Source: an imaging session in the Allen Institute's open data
# Somatostatin cells whose favourite picture depends on where the eye points

Somatostatin (Sst) interneurons are often described as pooling the activity around them and returning broad inhibition. In this patch of one mouse's primary visual cortex they were far more particular. Each cell favoured a few of eight familiar pictures, and most held that preference for an hour. Yet a small turn of the eye gave 14 of 20 cells a different favourite, and eye position predicted their flash-to-flash responses better than running or pupil size did.

The cells also disagreed about what to do when the picture changed. Some responded more and some less, so their average showed almost nothing on the first flash. The mouse held a surprise too. It missed 82% of the changes as judged by its licking, but it braked hard after changes to certain pictures, and these were the changes that the Sst cells marked most clearly.

## The circuit and the experiment

Other work has established that Sst cells inhibit the dendrites of pyramidal neurons and gather excitation from a wide stretch of cortex. They tend to prefer large stimuli, and their responses grow during running (Dipoppa and colleagues, Neuron, 2018). They are themselves inhibited by a second class of interneuron, the VIP cells.

Here 21 Sst cells were imaged 275 micrometres deep, around the bottom of layer 2/3, in a six-month-old male mouse. The cells made the calcium indicator GCaMP6f. Responses are given as rises in fluorescence, which follow firing only indirectly.

The mouse was head-fixed on a running disc. A natural picture flashed for a quarter of a second every three quarters of a second, with grey between flashes. After a variable number of repeats the picture changed, and a lick within 0.75 seconds earned water. Licking too early, as the mouse often did, postponed the change. The hour held 4,649 flashes, 239 changes and 158 omitted flashes. Five minutes of grey screen came before and after it, and the session ended with ten showings of a 30-second film. The mouse had seen these pictures in 29 earlier sessions, and it ran for 85% of the hour.

Twenty cells responded to picture onset, and counts below refer to them. The remaining cell is described last.

## 1. The cells respond broadly but have lasting preferences

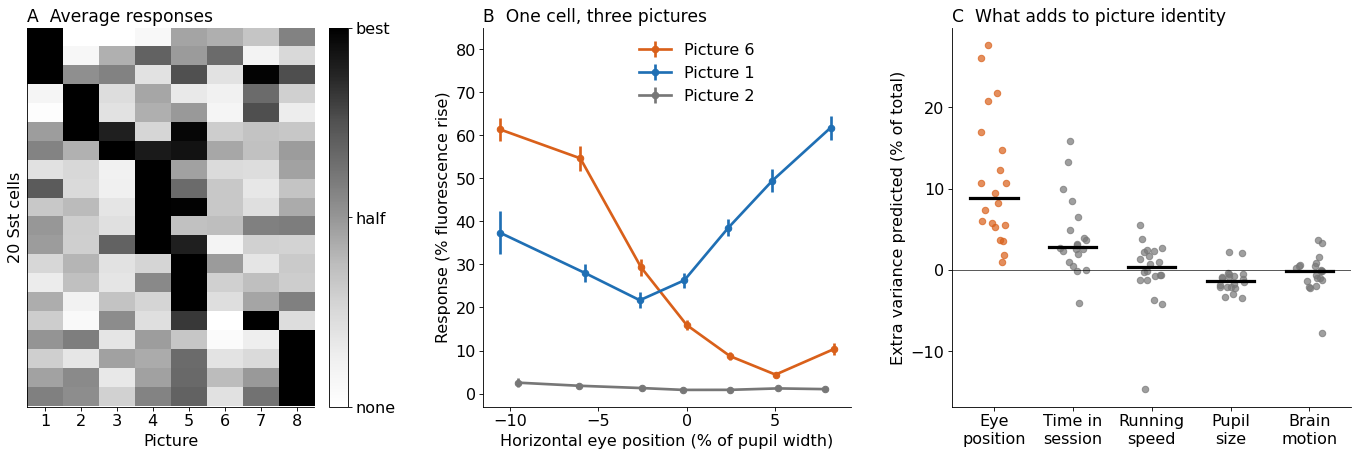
Population fluorescence began to rise about 70 milliseconds after a picture appeared and peaked at 270 milliseconds. The typical cell responded measurably to all eight pictures, but only three drove it above half of its best response (panel A). Its favourite evoked 2.8 times its average response to the others, measured on flashes not used to choose the favourite. Seven of the eight pictures were the favourite of at least one cell.

Together the cells identified the picture on 88% of single held-out flashes, where guessing gives 12.5%. Removing all the surrounding background glow left this at 87%. Running, licking, the eye and brain motion together could not identify the picture above chance.

The preferences lasted. A cell's profile across the eight pictures correlated at a median of 0.90 between the two half-hours, and 15 of 20 cells kept their favourite. Response size fell by 22%. The background signal fell by the same proportion, so the decline could be either habituation or a slow change in the imaging.

Neighbouring Sst cells therefore cannot all be reporting the same local average. Each probably draws on a differently weighted set of pyramidal neurons.

## 2. A small turn of the eye changes those preferences

The eye made about eight quick horizontal movements a minute and drifted between them. Flashes seen in the outer quarters of its range differed in eye position by 12% of the pupil's width. That is very roughly 5 to 10 degrees, assuming a typical mouse eye.

With the mouse running in both cases, this shift changed the favourite picture of 14 of 20 cells, some of them by tipping a near tie. When the eye record was displaced in time, typically four cells switched and never more than seven. Profiles at the two eye positions correlated at 0.61, against 0.96 by chance. The clearest cell (panel B) responded to picture 6 with a 55% rise when the eye was to one side and an 8% rise when it was to the other. Over the same shift its response to picture 1 grew from 29% to 55%.

Picture identity predicted 24% of the variance in a typical cell's held-out responses. Horizontal eye position added 9 percentage points, and up to 28 in single cells (panel C). It beat chance in 19 of 20 cells. Time in the session added 3 points, running speed less than 1, and pupil size and brain motion nothing. The contribution of the eye was undiminished when all of these were taken into account.

Two observations point to the retinal image as the cause. First, eye position added only 1 point when treated as a volume control common to all pictures, so its effect was specific to each picture. Second, when the eye jumped between two flashes of the same picture, the responses shifted at once in the predicted direction (median correlation 0.50 over 251 jumps). They had not shifted on the flash before.

The likely mechanism is that the eye slides different edges and textures over the receptive fields that feed each cell. If so, pooling does not blur that detail away. A recent preprint traces much of the response variability in marmoset visual cortex to eye movements (Ressmeyer and colleagues, bioRxiv, 2026). In this mouse, though, eye position did not explain the fluctuations that cells shared. Pairs correlated at about 0.2 whether or not it was accounted for.

## 3. A change of picture pushes cells in opposite directions

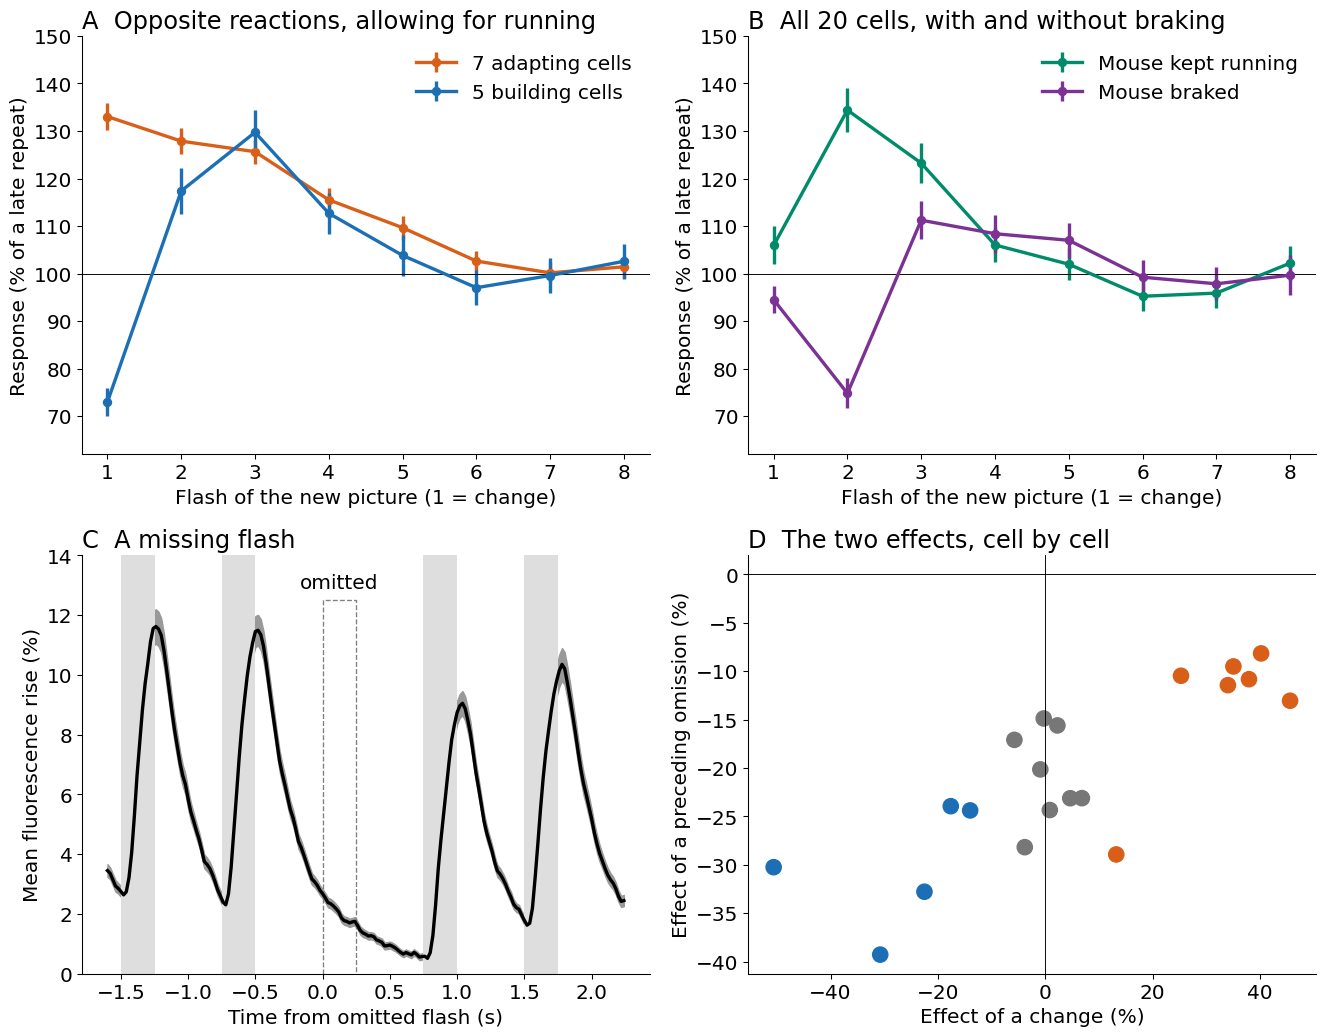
The population's response to a changed picture was 98% of its response to the same picture late in a run of repeats. That flat average concealed two tendencies (panel A). Seven "adapting" cells responded 13 to 46% more to the change and then declined. Five "building" cells responded 14 to 51% less and needed further flashes to reach full strength. These figures allow for running, pupil size and eye position.

The other eight cells lay in between, so this looks like a continuum. The balance depends on the measure. Removing all background glow left six adapting and seven building cells, while detected calcium events, which catch only the larger responses, grew by about a third at a change. Each cell's place on the continuum was nonetheless very stable, correlating at 0.94 between the half-hours.

The population as a whole peaked late, at a time that depended on the mouse (panel B). When it kept running, the peak came on the second flash of the new picture, 34% above the eventual level. When it braked, as it did after more than half of the changes, that response was instead 25% below, and a smaller peak came on the third flash. Either way the response had settled by the sixth. Inhibition from these cells would thus be strongest only when the time to answer has passed.

Both tendencies are known under sustained stimulation, where 68% of Sst cells weakened and 32% strengthened (Heintz and colleagues, Nature Communications, 2022). Adapting cells may inherit the fatigue of the pyramidal neurons that drive them. Building cells may be held back at first by other interneurons that a change excites. Neither input was recorded here.

## 4. An omitted flash evokes nothing and weakens the next response

When an expected flash failed to come, fluorescence simply continued to decay (panel C). All 21 cells together produced one detected calcium event in 158 omissions. Ten minutes of grey screen yielded seven events, against 7,220 in the task hour. Sparse spikes could escape detection, but strong activity required something on the screen.

A fatigued cell should recover during a pause, yet all 20 cells responded less after an omission, by a median of 22%. Part of that figure depends on allowing for the fading glow of earlier flashes, and a cruder estimate gives 12%, with 14 cells reduced. The cells that responded least to a change also lost most after a pause (panel D; rank correlation 0.80). Building cells appear to need recent exposure to the same picture.

Pyramidal synapses onto Sst cells strengthen with repeated use, which would fit. In slices of somatosensory cortex, however, most of that strengthening fades with a time constant near 50 milliseconds (Marchionni and colleagues, Journal of Neuroscience, 2022). Only its small slow component could bridge the half-second gaps used here. Another candidate is inhibition from VIP cells, which in this task ramp up during omissions of familiar pictures (Garrett and colleagues, eLife, 2020). They would be most active just as the next flash arrives.

## 5. The cells best mark the changes that make the mouse brake

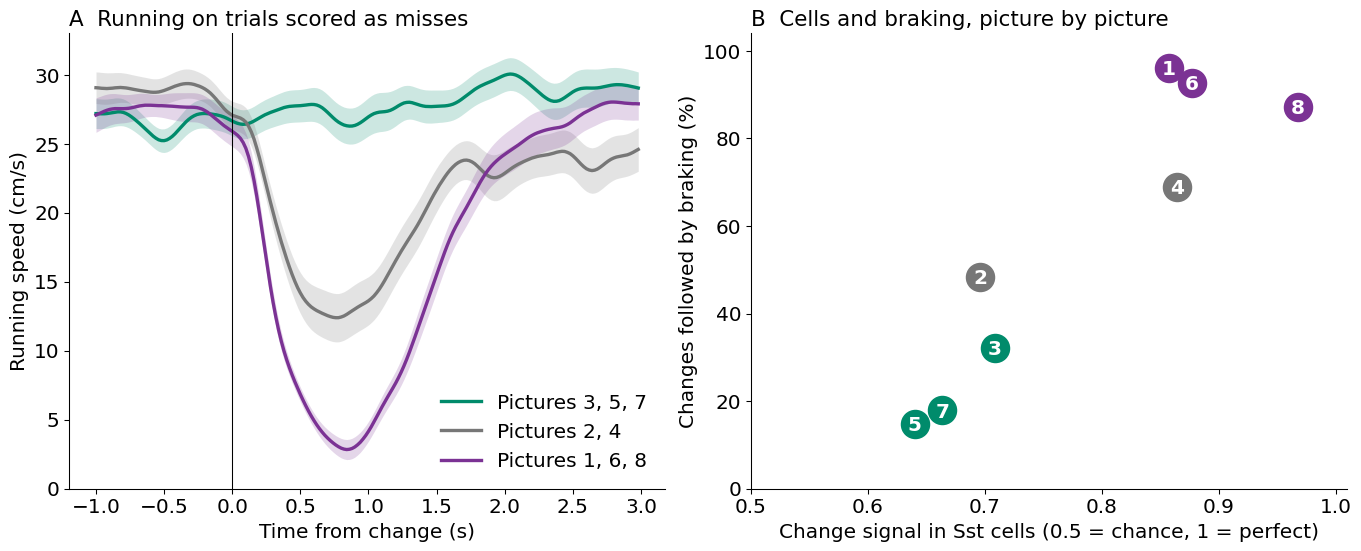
The mouse licked in time on 42 of 234 scored changes (18%) and on 2 of 32 sham changes. Its running showed that it registered many more. Counting a fall in speed of more than half as braking, it braked on 39 of 40 hits and on 90 of 185 misses that began with it running. On about 40% of those braked misses it did lick within 1.5 seconds, too late for water. It braked on only 3 of 30 sham changes.

Braking depended on which picture arrived (panel A). It followed 92% of changes to pictures 1, 6 and 8, starting about 150 milliseconds after the change. It followed only 22% of changes to pictures 3, 5 and 7. Ordinary repeats of either group were followed by braking 12% of the time. The division held in both half-hours, and also on trials with no lick for three seconds.

The Sst cells identified the neglected pictures about as well as the others (85% against 78% correct on change flashes). What differed was how clearly they marked a picture as newly arrived. On a scale where 0.5 is chance and 1 is perfect, their average activity separated changes from repeats at 0.50, while the pattern across cells reached 0.77. The pattern scored 0.89 for the three braking pictures and 0.67 for the three neglected ones, a gap that narrowed if each picture was allowed its own pattern. Across all eight pictures it tracked the rate of braking (panel B; rank correlation 0.81, p = 0.015).

Braking is unlikely to have produced this pattern by itself. Spontaneous braking during repeats did not evoke it (0.52), and the gap between pictures was already present in the first 200 milliseconds (0.81 against 0.60). Against a direct role in the decision, the pattern did not predict on which showings of a given picture the mouse would lick. It predicted braking on those showings only weakly (0.63), and not reliably in the first 200 milliseconds. My guess is that some pictures cause a larger disturbance in visual cortex when they first appear, and that the Sst cells and the braking both reflect it. With eight pictures, this remains a suggestion.

## 6. Running raises responses, but only up to a point

All 20 cells responded more when the mouse ran than when it stood still, by a median factor of 1.9. The effect saturated early: responses above 30 cm/s were at most 15% larger than those at 10 to 20 cm/s. This saturation, in a mouse that seldom stood still, explains why speed predicted so little of the variance.

Even a brief stop was enough. During three long rests the pupil narrowed by 18%, the mouse licked often, and responses fell to about 43% of their running size. During brief stops the pupil barely changed, yet responses fell to about 55%, with or without licking. Most of the effect therefore arrives within a second or two, and probably reflects a fast signal tied to movement more than a slow change in arousal. The first minute of the task, left out of the brief stops, was an exception. Responses were then about 1.5 times their expected running size even while the mouse stood still, perhaps because the circuit had not yet adapted to the flashes.

Pupil size was not a general guide to responsiveness. Its fluctuations during running had no detectable effect, and it widened by 13% over the hour while responses shrank. On the grey screen, running changed the typical cell's fluorescence by less than 0.1%. Dipoppa and colleagues did find an increase on grey, but this mouse stood still there for only 24 seconds. In these cells, behavioural state seems to scale visual drive that is already present.

## 7. A film drives the cells three times harder, and gaze matters again

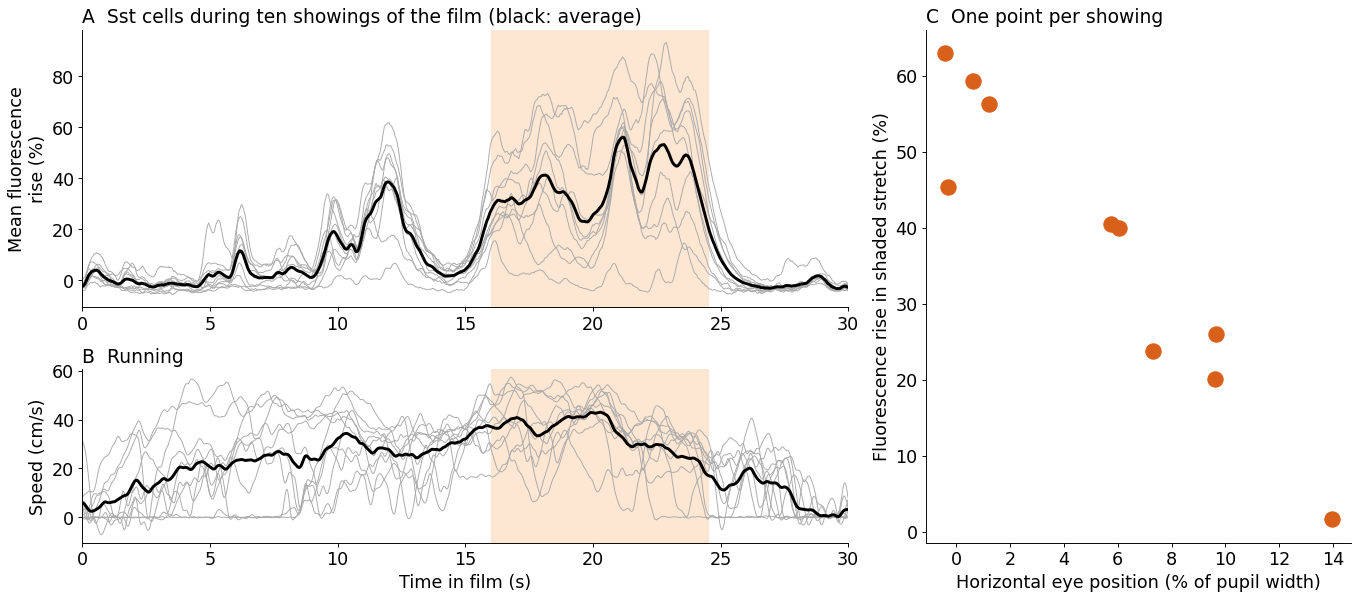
The average flash used only a small part of the cells' range. Nineteen of 20 peaked higher during the film than for their best picture, by a median factor of 3.2. Typical peaks were 59% for the film and 16% for the picture. Some of the difference must come from calcium accumulating under continuous stimulation. Still, the cells that built up over repeated flashes gained most from the film (rank correlation 0.58 in that direction), as expected if they favour sustained input.

The cells largely agreed on which part of the film was effective. Eighteen peaked between its 16th and 25th seconds (panel A), and pairs of cells correlated at 0.57 over the whole film. That mostly reflects switching on and off together, as they also did with the flashes (0.44). Within the effective stretch pairs correlated at only 0.18, about the same as in their picture preferences (0.17). Even under strong drive, each cell kept its own time course.

The mouse's running followed the film as well (panel B). It averaged nearly 40 cm/s during seconds 16 to 20 and almost stopped in the last two seconds of all ten showings. Running alone did not produce the activity: equally fast running in the first nine seconds came with a 3% rise in fluorescence, against 40% in the effective stretch.

That stretch evoked anything from a 2% to a 63% rise on different showings, and eye position accounted for most of the spread (panel C). The correlation was −0.95, against 0.33 for running speed. It remained −0.84 after allowing for speed and order of showing. On the showing when the eye was turned furthest, the population stayed nearly silent through its best scene. Probably the effective part of the scene then missed the receptive fields. A smaller peak near 12 seconds was unrelated to horizontal eye position, though it may have followed vertical position (0.76, again on only ten showings).

## 8. One cell responds when one picture disappears

The twenty-first cell had no onset response beyond its background and almost ignored the film. It was active mainly after picture 1 vanished. Its fluorescence reached half height 170 milliseconds after the picture went off and peaked at 300 milliseconds. This happened after about a third of that picture's flashes, spread over 26 of its 29 runs, and was equally strong in both half-hours. No other picture gave much more than a tenth of this response.

The cell stayed quiet when picture 1 was omitted, so it needed a real disappearance and was not anticipating the next flash. It may be driven by the reversal of local contrast as the screen returns to grey, or it may rebound from inhibition. With this cell included, every recorded cell responded to something shown. Cells were found by their fluorescence, however, so silent ones may have been overlooked.

## What this suggests

These results come from 21 cells in one mouse, with no recording of their inputs or targets. In that sample, Sst activity depended on what fell on the retina, on what had fallen there in the previous few seconds, and on whether the animal was running. Averaging across cells hid the first response to a change, and averaging across eye positions hid how far their preferences could shift. If their output follows their calcium, the pattern of inhibition on nearby dendrites is rearranged each time the eye moves, even when the screen shows the same well-known picture.

